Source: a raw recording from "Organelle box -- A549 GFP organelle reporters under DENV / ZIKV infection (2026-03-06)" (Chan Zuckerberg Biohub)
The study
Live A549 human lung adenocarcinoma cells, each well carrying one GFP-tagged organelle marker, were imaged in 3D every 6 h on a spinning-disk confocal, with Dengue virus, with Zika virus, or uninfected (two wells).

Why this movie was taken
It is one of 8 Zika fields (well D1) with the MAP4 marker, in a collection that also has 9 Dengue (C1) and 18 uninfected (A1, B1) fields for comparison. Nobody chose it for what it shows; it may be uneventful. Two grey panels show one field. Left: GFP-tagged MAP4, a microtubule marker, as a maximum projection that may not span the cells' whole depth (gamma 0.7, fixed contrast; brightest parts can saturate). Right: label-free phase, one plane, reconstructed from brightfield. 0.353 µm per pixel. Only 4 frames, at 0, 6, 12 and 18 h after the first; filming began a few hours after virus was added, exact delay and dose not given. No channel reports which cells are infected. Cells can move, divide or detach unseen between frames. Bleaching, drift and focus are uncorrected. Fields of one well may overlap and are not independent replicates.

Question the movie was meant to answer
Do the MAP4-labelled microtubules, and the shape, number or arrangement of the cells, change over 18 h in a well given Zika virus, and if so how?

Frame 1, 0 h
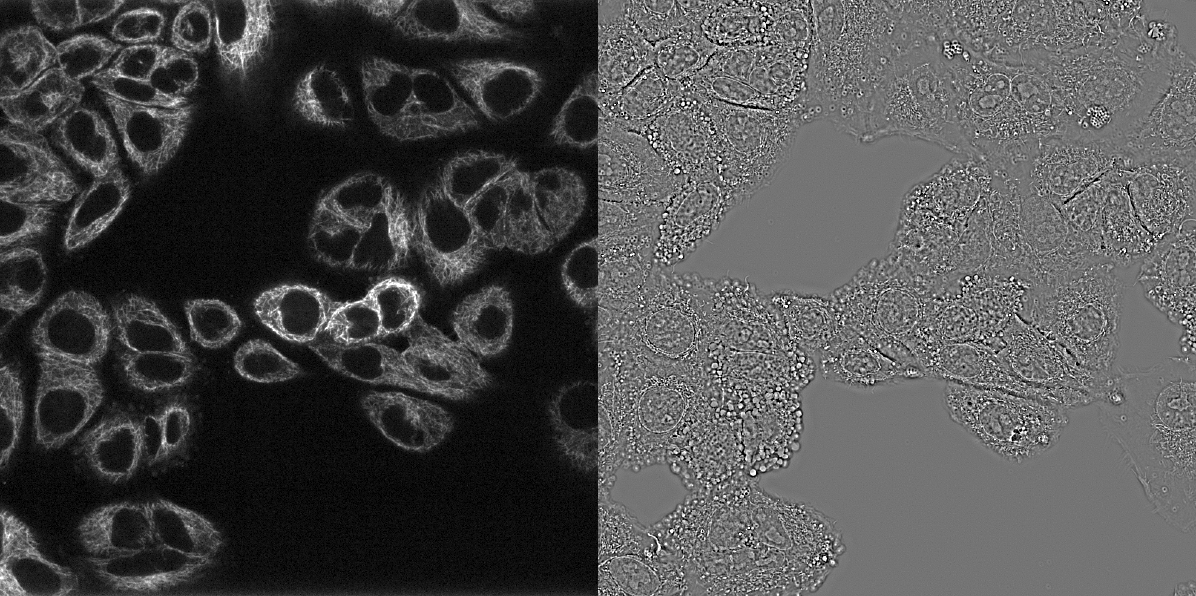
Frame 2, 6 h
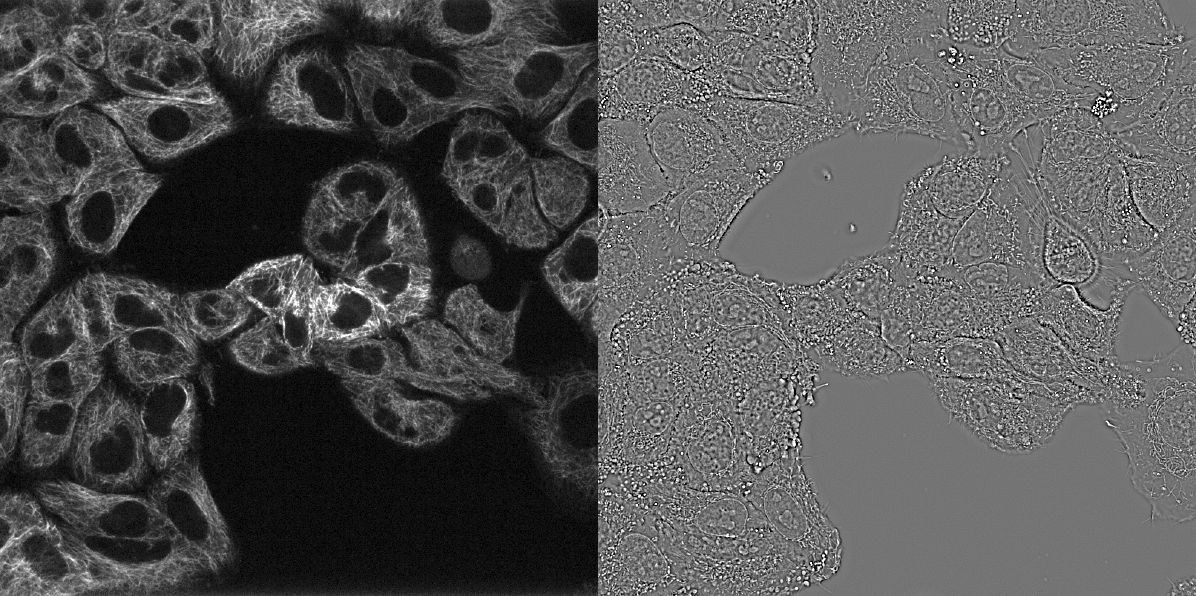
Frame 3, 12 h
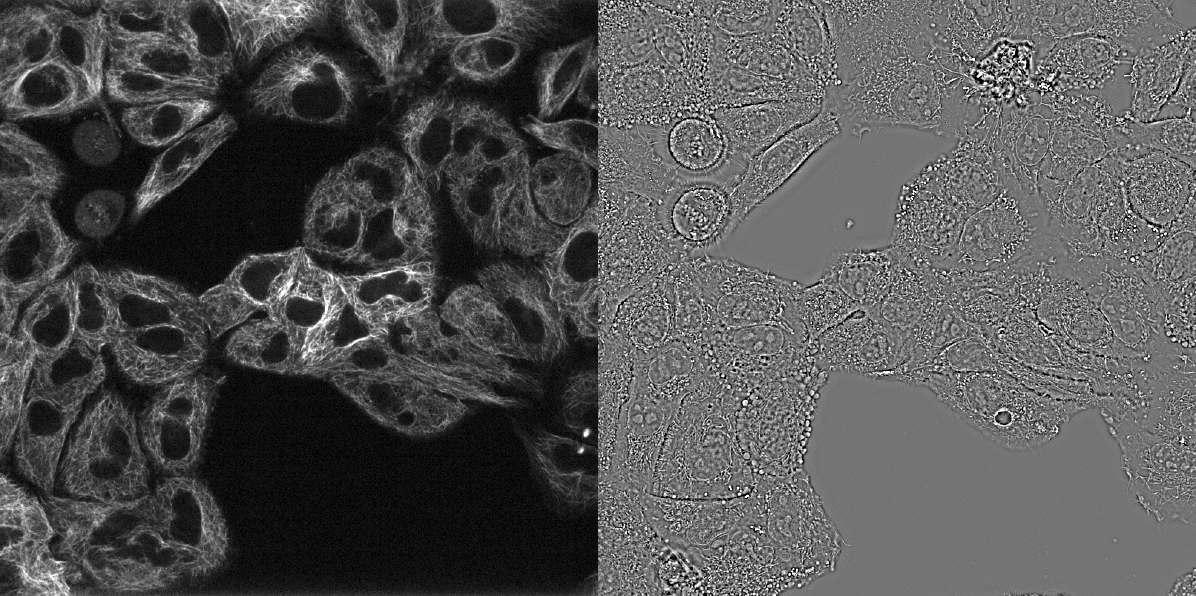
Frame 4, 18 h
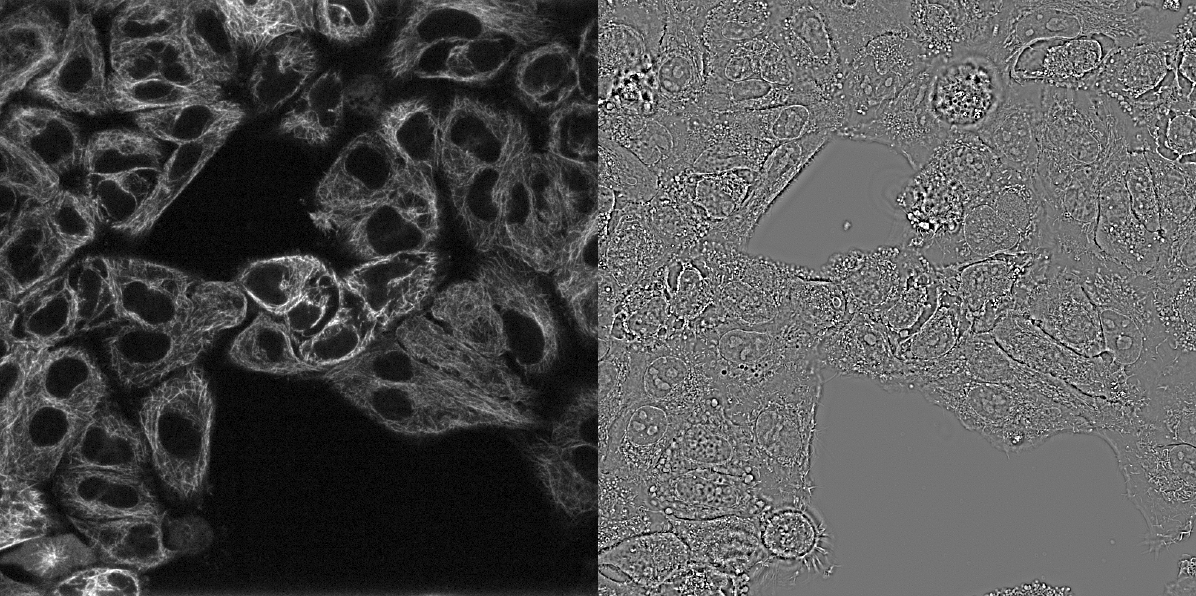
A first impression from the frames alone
A crescent-shaped MAP4-free space wraps a rounded, MAP4-containing body. The cluster is spread and continuous at 12 h. At 18 h it is compact, with a sharp crescent gap and small holes beside a body that keeps filaments, and bright MAP4 lines the rim. A crescent around a round inner body is typical of a cell held in another cell's vacuole, but ER-derived Zika vacuoles (reported in HeLa cells, fibroblasts and astrocytes, PMC7697661) or a retraction gap between neighbours are also possible. The explanations differ in one feature: engulfment predicts a second nucleus inside the body, a virus-induced vacuole predicts a membrane-bound empty lumen, and a retraction gap is open to the medium.

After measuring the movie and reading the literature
Clear crescents beside nuclei in Zika-exposed cells
Eighteen hours into filming, a few lung cells in the Zika-exposed well contain clear spaces curving around or clustering beside the nucleus with microtubules on both sides, which looks like known Zika-induced vacuoles, although the first one noticed could also be a gap between neighbouring cells.

The crescent is real, but its nature is undecided: the test that matters, whether the space is closed in z, cannot be run on a projection, and no label reports membrane, ER or infection.

At 18 h a continuous MAP4-poor arc, with 4-8 µm between its inner and outer rims, curves round a body that has filaments and a nucleus; the gap is 4-14% of rim intensity along most of the arc. The same box was full at 12 h (144 against 26). The single-plane phase image shows the same sharp-walled space, so projection did not create it. Projection can hide a roof, floor or opening, and 6 h sampling hides how it formed.

It is not unique. I marked 22 phase features at 18 h in three Zika fields, in partly blind shuffled crops. Rechecked against MAP4, one was a double count and only 9 of 21 had a clear lumen with MAP4 on both sides: two in the main field, seven in ZIKV_5, none in ZIKV_3; four were partial and eight failed. The strongest are in ZIKV_5: two neighbours with many holes, a ring around a nucleus, and a large cell with lumens and a peripheral arc. No control field had a clear case at 18 h, nor any field at 12 h, and I saw no multi-hole or ring cell at 0 or 6 h.

Against this, an uninfected field at 0 h has a sharp-walled MAP4-free lens between neighbours, and the main field at 12 h has a cell ringed by a thin dark border. The focal arc also follows former cell borders. So a retraction gap (about 42%) nearly matches vacuolation (about 50%) at the focal site, whereas multiple holes within apparent single cells favour vacuolation in ZIKV_5 (about 70%). Engulfment is unlikely (about 6%): the inner nucleus was present at 12 h and five main nuclei are counted by eye at both times. The automatic detector fired on some control and early frames and missed the focal crescent, so I do not rely on it.

Virus as cause is inferred from one unreplicated well. Zika-induced ER-derived vacuolation is reviewed in PMC6971992, and a microtubule cage in Zika-infected A549 is in PMC13288479. The primary vacuolation paper was not readable. What remains possibly new is only the live geometry: lumens opening between a perinuclear MAP4 basket and an outer shell. That any cage shapes the vacuole is untested. The record carries no paper.

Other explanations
(a) Gap between retracting neighbours: about 42% for the focal crescent, 15-20% for the ZIKV_5 cells. For: the arc follows former cell borders, the rim's owner is unclear, nuclei are conserved; uninfected2_1 at 0 h has a sharp-walled, MAP4-free lens between cells, and the main field at 12 h already has a cell ringed by a thin dark MAP4 border; one ZIKV_3 feature is plainly such a crack. Against: the focal site also has round holes, and several separate holes inside one apparent cell (ZIKV_5) are hard to get from retraction. (b) Engulfment/entosis: about 6% focal. For: the inner body has a nucleus, as the reader's test asked; a large space round an inner cell is described for entosis (PMC10907354, abstract). Against: a cell's own nucleus gives the same result, the nucleus was there at 12 h, no crescent-shaped host nucleus seen. Not excluded without membrane labels and short intervals. (c) Non-viral stress in this well, phototoxicity or medium: about 10-15% for the set; three other wells lack it at 18 h but the Zika well is unreplicated. (d) Artefact: about 2%, two channels agree.

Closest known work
Nearest opened: PMC6971992 (passages read), a review stating that time-lapse and EM showed extensive ER-derived vacuoles ending in paraptosis-like death in Zika-infected cells. Same: large clear vacuoles after Zika. Differs: no microtubule split or crescent in the passages read. PMC13288479 (passages read): Zika-infected A549 form a microtubule cage around nucleus and replication vesicles by 24 h; same cell, virus and a perinuclear microtubule shell, but immunofluorescence, and the passages describe no clear lumens. PMC7697661 (passages): vacuoles in neural progenitors; the HeLa/fibroblast/astrocyte claim is its citation of Monel 2017. PMC7508361 (passages): vacuolation in myoblasts. PMC9555206 (passages): vacuoles in progenitors, fewer with heparin. PMC9431523 (passages): Zika in A549, rounding and impedance fall from about 24 h. PMC5470047 (Monel 2017): not open, so its microtubule data and vacuole shapes are unchecked. PMC10907354: abstract only, entosis.

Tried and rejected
Automatic phase detector, four settings. At (18,45,.25) with MAP4 gate: 4, 0, 4 at 18 h in ZIKV_2, 3, 5, none in controls, but also 1 in ZIKV_2 at 0 h. At (18,35,.32): 6, 2, 7 at 18 h, but also 2 in uninfected1_4 at 0 h, 1 at 12 h and 1 at 18 h in uninfected2_1, 1 in DENV_1 at 12 h, and 2 and 1 in ZIKV_2 at 0 and 12 h. At (14,45,.22) almost nothing. (14,35,.28): 3, 0, 1 at 18 h, with a hit in uninfected2_1 at 0 h. On the overlay it missed the focal crescent and ZIKV_3, so its nulls prove little. My phase-only shuffled count was only partly blind, had one double count and overcounted: 8 of 21 failed the MAP4 check. Five 12 h features in four crops were ambiguous, including in DENV_1 and uninfected1_4; on inspection they look like cell-border gaps. Rejected: the second-nucleus test as proof of engulfment; a claim that all three Zika fields show the MAP4 split; 'none outside in controls' as an absolute.

